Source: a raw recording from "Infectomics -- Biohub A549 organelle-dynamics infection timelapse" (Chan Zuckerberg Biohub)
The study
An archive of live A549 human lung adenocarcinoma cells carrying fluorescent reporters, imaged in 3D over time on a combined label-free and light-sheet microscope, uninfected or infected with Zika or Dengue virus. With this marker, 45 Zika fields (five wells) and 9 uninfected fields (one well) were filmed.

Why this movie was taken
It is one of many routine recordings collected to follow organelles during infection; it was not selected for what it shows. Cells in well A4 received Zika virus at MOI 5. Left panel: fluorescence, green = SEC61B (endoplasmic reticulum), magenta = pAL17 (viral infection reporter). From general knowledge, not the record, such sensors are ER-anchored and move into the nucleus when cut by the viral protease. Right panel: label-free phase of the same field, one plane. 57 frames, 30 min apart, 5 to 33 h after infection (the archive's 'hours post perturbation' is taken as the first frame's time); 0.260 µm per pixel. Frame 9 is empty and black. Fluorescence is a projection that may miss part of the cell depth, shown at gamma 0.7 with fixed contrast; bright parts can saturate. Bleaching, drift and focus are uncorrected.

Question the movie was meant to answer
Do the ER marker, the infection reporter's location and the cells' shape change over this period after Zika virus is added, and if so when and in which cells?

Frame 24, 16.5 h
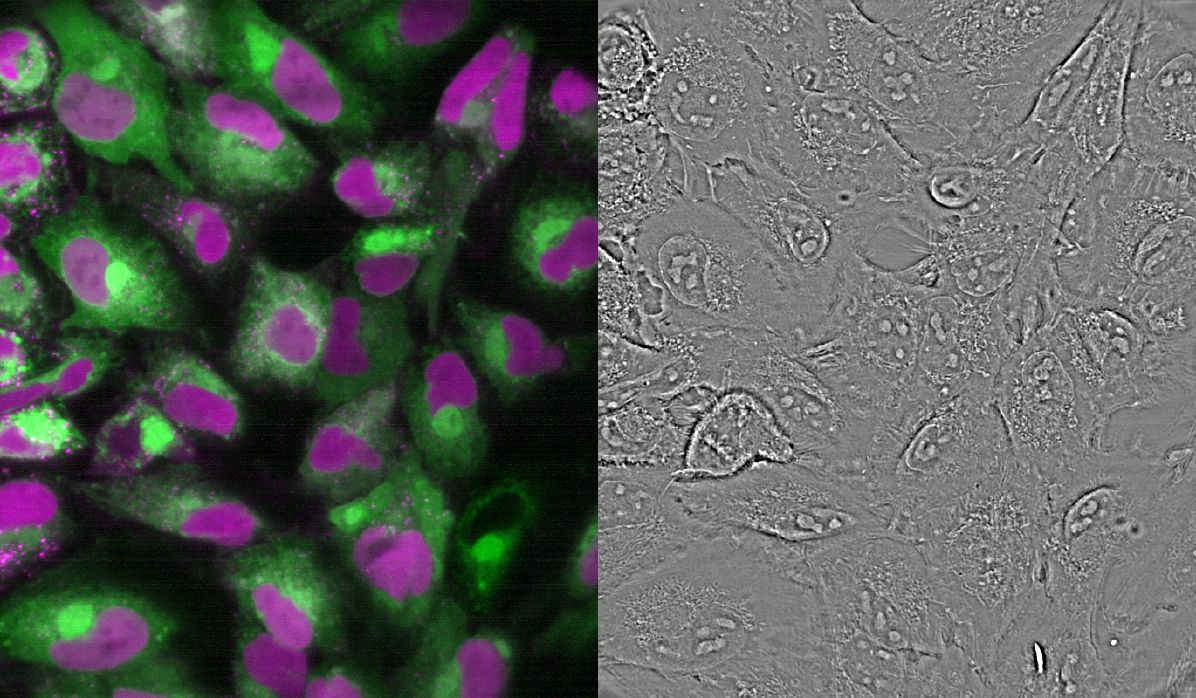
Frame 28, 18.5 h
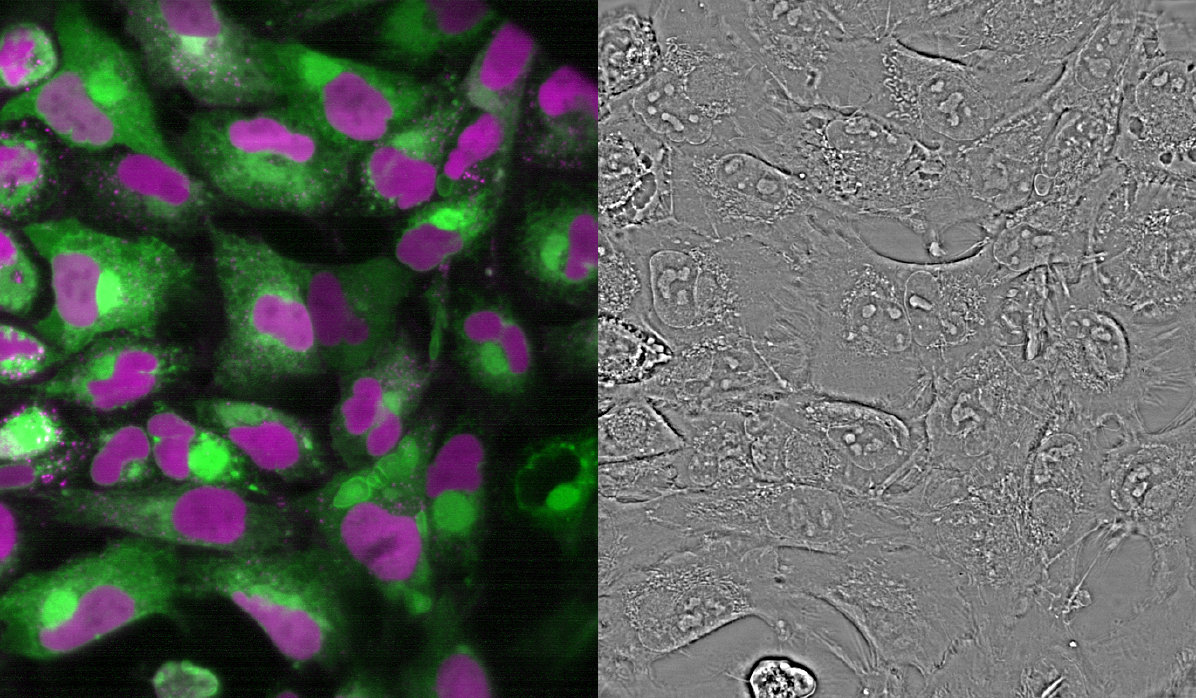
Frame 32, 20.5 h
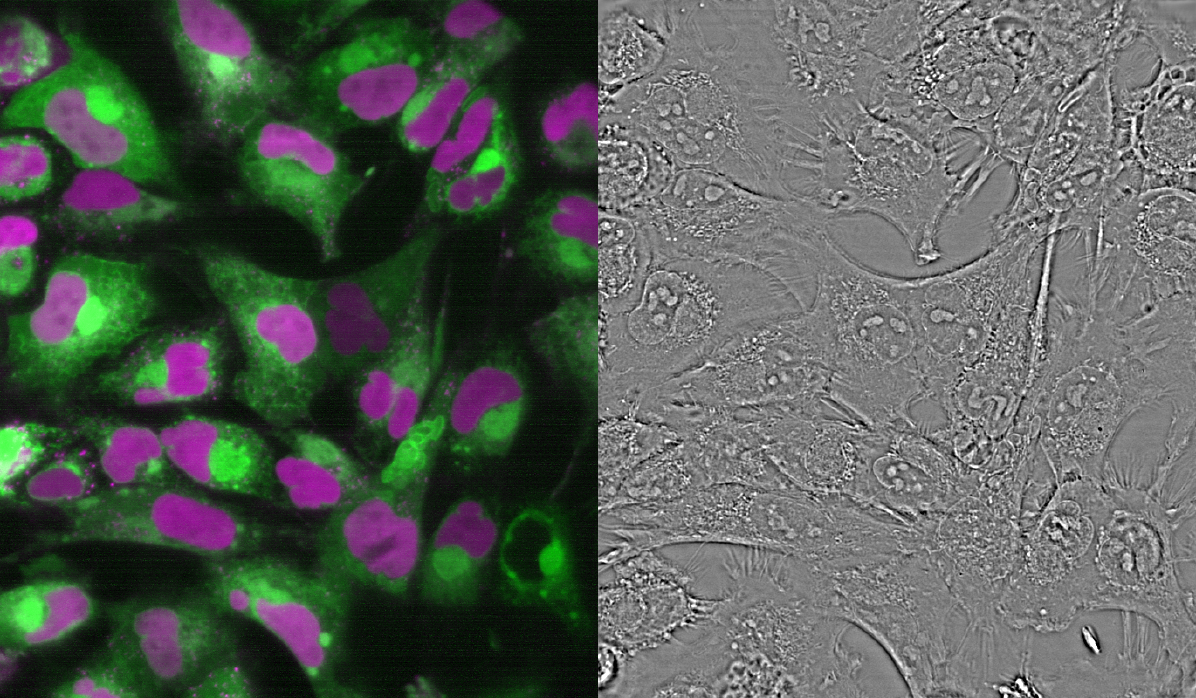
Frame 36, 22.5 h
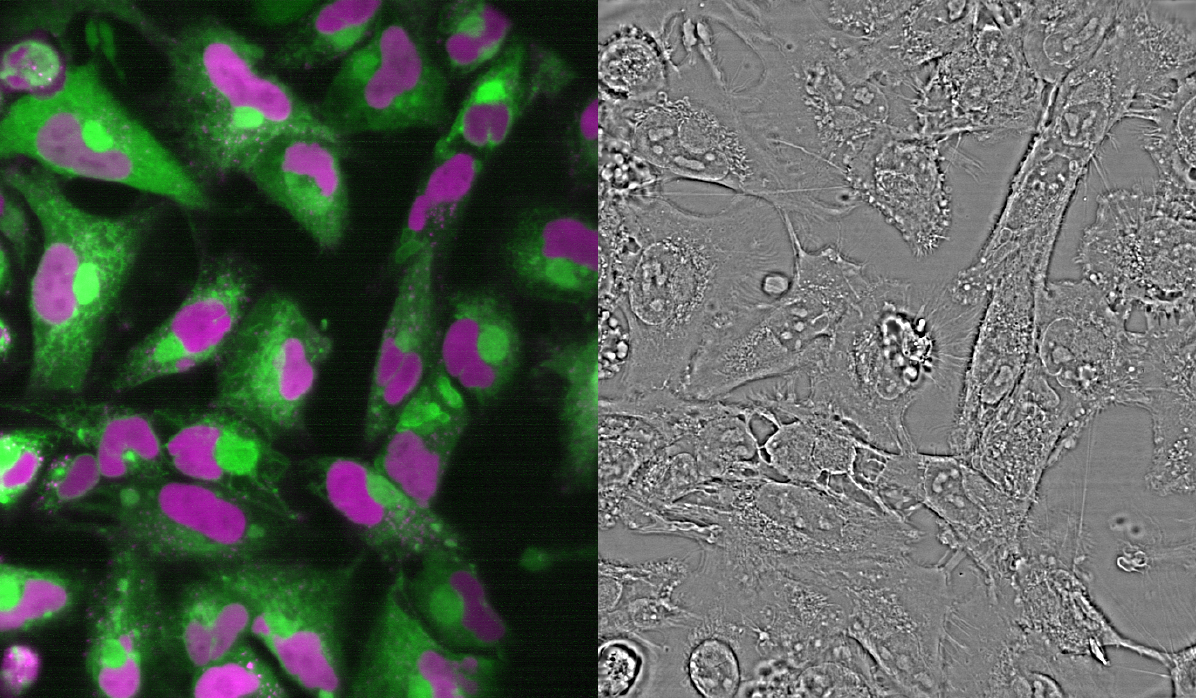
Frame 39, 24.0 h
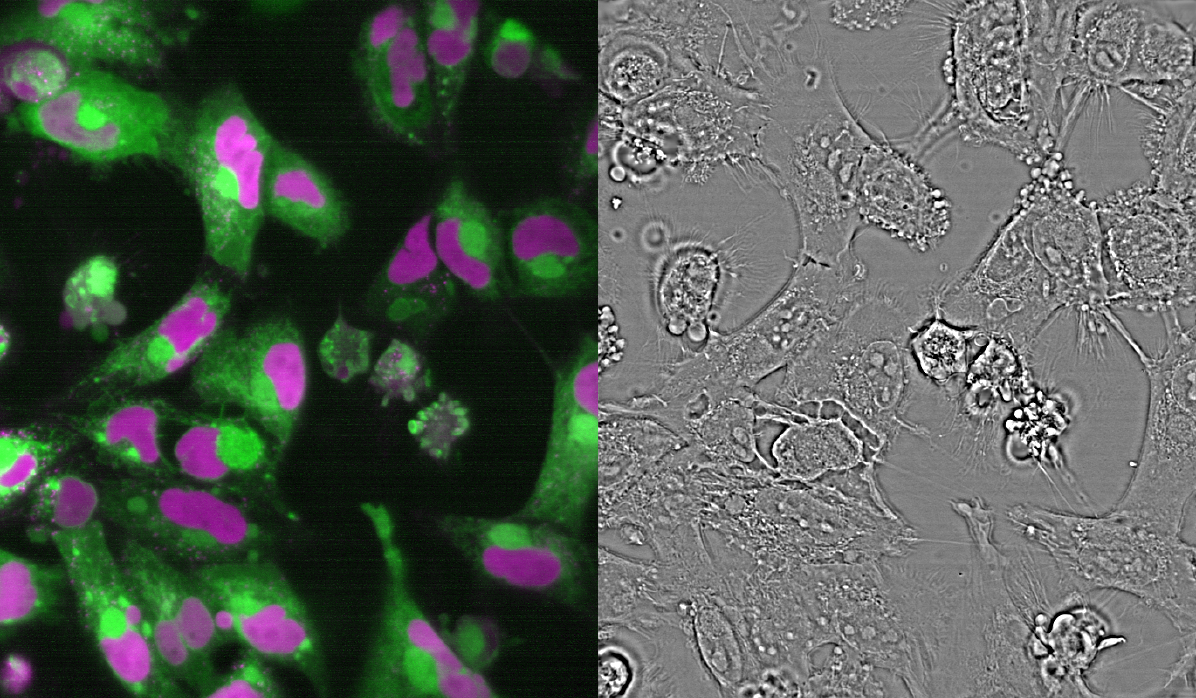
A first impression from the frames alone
The compact ER mass survives open mitosis and goes whole to one daughter. In three divisions the frames show pAL17 dispersing around a dark chromosomal zone while the SEC61B mass stays compact and then lies in only one daughter. Ordinary ER is shared between daughters (established knowledge). Inference: the mass is a cohesive, possibly centrosome-tethered body, so one daughter may receive most of the replication membrane. Stacked ER from SEC61B overexpression could behave alike, though none was noted in the uninfected fields.

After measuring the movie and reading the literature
Zika-infected cell's ER clump mostly enters one daughter
In five of six measured divisions of cells from Zika-treated wells that had a dense clump of endoplasmic reticulum, about nine-tenths or more of the bright clump ended up in one daughter; in the sixth it was split almost evenly, and what causes this was not tested.

What is missing comes first. These movies carry no centrosome, viral RNA or viral protein label, no 3D stack, and no uninfected cell with a compact ER mass dividing. The tether and the 'replication membrane' are therefore untested.

What is seen: in the three divisions named, the dense SEC61B mass stays visible while the nucleus opens and then lies in one daughter. The bright-mass share is 1.00 in two and about 0.9 in the third, whose sister receives small pieces. In the almost unsaturated case the area barely changes, 994-1147 px. In the first it dips to 803 px and recovers; in the third it nearly doubles afterwards, so conservation is not general. The nuclear reporter peak falls at each opening.

I measured ten divisions in four Zika wells. Eight of ten still have at least 0.85 of the bright mass in one daughter at the last frame measured; two do not (0.68 and 0.55). Of six with a compact mass beforehand, five gave it mainly to one daughter; one, in B2, split it. That grouping was made by eye with the outcome known. In two of the five (A3 R, B3 E2) the mass dims, blurs or breaks up for a frame or two while the cell is round, so its persistence there is not shown.

Controls: five of seven sister pairs stay at 0.52-0.60, one drifts to 0.78, one reaches 0.94. Unequal share alone is thus not diagnostic. Compact bodies are rarer in the control field (4-9 detections against 19-75 per movie, repeat counts), and both control movies show the same area.

Artefacts: projection could hide a second piece in depth or make a loose mass look solid; saturation flattens peaks in two cases; the cut-off ignores dim sibling patches. None explains the nearly unsaturated case with separated daughters.

Best reading (inference): infection makes a cohesive ER body that usually falls into one daughter as a lump. Zika is known to gather replication vesicles and ER at the MTOC in A549 cells and to build its compartment round the centrosome. The nearest result is from 2006: aggresomes follow one spindle pole into one daughter, and the sister can form another. What remains new is that pattern for an ER mass in Zika-treated cells, with exceptions. I found no flavivirus report, but searched only openly licensed titles and abstracts.

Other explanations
1. Plain mechanics: one stiff lump must fall somewhere, with no tether. Nothing here argues against it; it needs only the seen cohesion. About 0.5, compatible with a viral origin.
2. Stacked ER from SEC61B overexpression, perhaps provoked by infection. Against: few compact bodies in the one control field, including bright SEC61B cells. Not excluded. About 0.2.
3. Stress aggresome. ZIKV aggresomes in A549 contain the replication vesicles and modified ER, so this is largely the same object; about 0.3, overlapping.
4. Projection or saturation. Could hide a second piece above or below, or make a loose mass look solid, and saturation makes the conserved peak in D1 and D3 uninformative. Against it as the whole cause: D2 is almost unsaturated at mitosis and daughters separate sideways. About 0.05.
5. Ordinary unequal mitosis. Control pairs: five of seven stay at 0.52-0.60, one reads 0.56 then 0.78, one 0.94 then 0.87. The share alone therefore does not discriminate, and peak ratios overlap (D3 1.23-1.38; control g 1.55-1.59). About 0.1.

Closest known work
Nearest, opened: PMC1750924 (passages). Polyglutamine aggresomes ride one spindle pole through normal mitosis into one daughter, and the clear sister often forms one de novo. Same pattern; differs in being protein aggregate, with no virus, and with centrosomes labelled.
PMC13288479 (opened, passages): ZIKV and WNV in A549 gather replication vesicles and modified ER at the MTOC in a vimentin-caged aggresome. Same virus, cell line and probably body; passages returned for mitosis, daughter and cell division describe no division of it.
PMC10754076 (opened, passages): flavivirus concentrates ER in one main replication compartment, live; no passage on mitosis or daughters returned.
PMC13517270 (opened, passages): ZIKV compartment round the centrosome, toroidal 96%; no mitosis passage returned.
PMC5303270 (opened, passages): ZIKV causes extra centriolar foci and multipolar mitoses; no ER inheritance in the passages.
PMC9640912 (opened, passages): live ER and protease reporter in dengue; nothing on mitosis returned.
PMC8699624 (abstract opening only): toroidal ZIKV viroplasm. PMC13337110 and PMC4554919 (abstracts only): symmetric and asymmetric mitotic ER partitioning.
Left as new: the same one-daughter pattern for an ER mass in Zika-treated cells, live, with exceptions.

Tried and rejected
'Always whole to one daughter': rejected (B2 R 0.55, E1 0.68, D3 pieces).
My earlier grouping of B2 R with loose patches: withdrawn, since a check shows a compact mass before its division.
Dominant share or peak ratio as the sole test: rejected, control g overlaps.
Area conservation as general evidence: kept for D1 (with a dip to 803 px) and D2 only.
Control movies as independent: rejected.
Not done: spindle-pole position, daughter fate, 3D volume, blind scoring. No calls remained to run more. Two B3 divisions (f14-16, f17-19) were seen as skewed but not measured; centres were placed by hand and the list is not exhaustive.

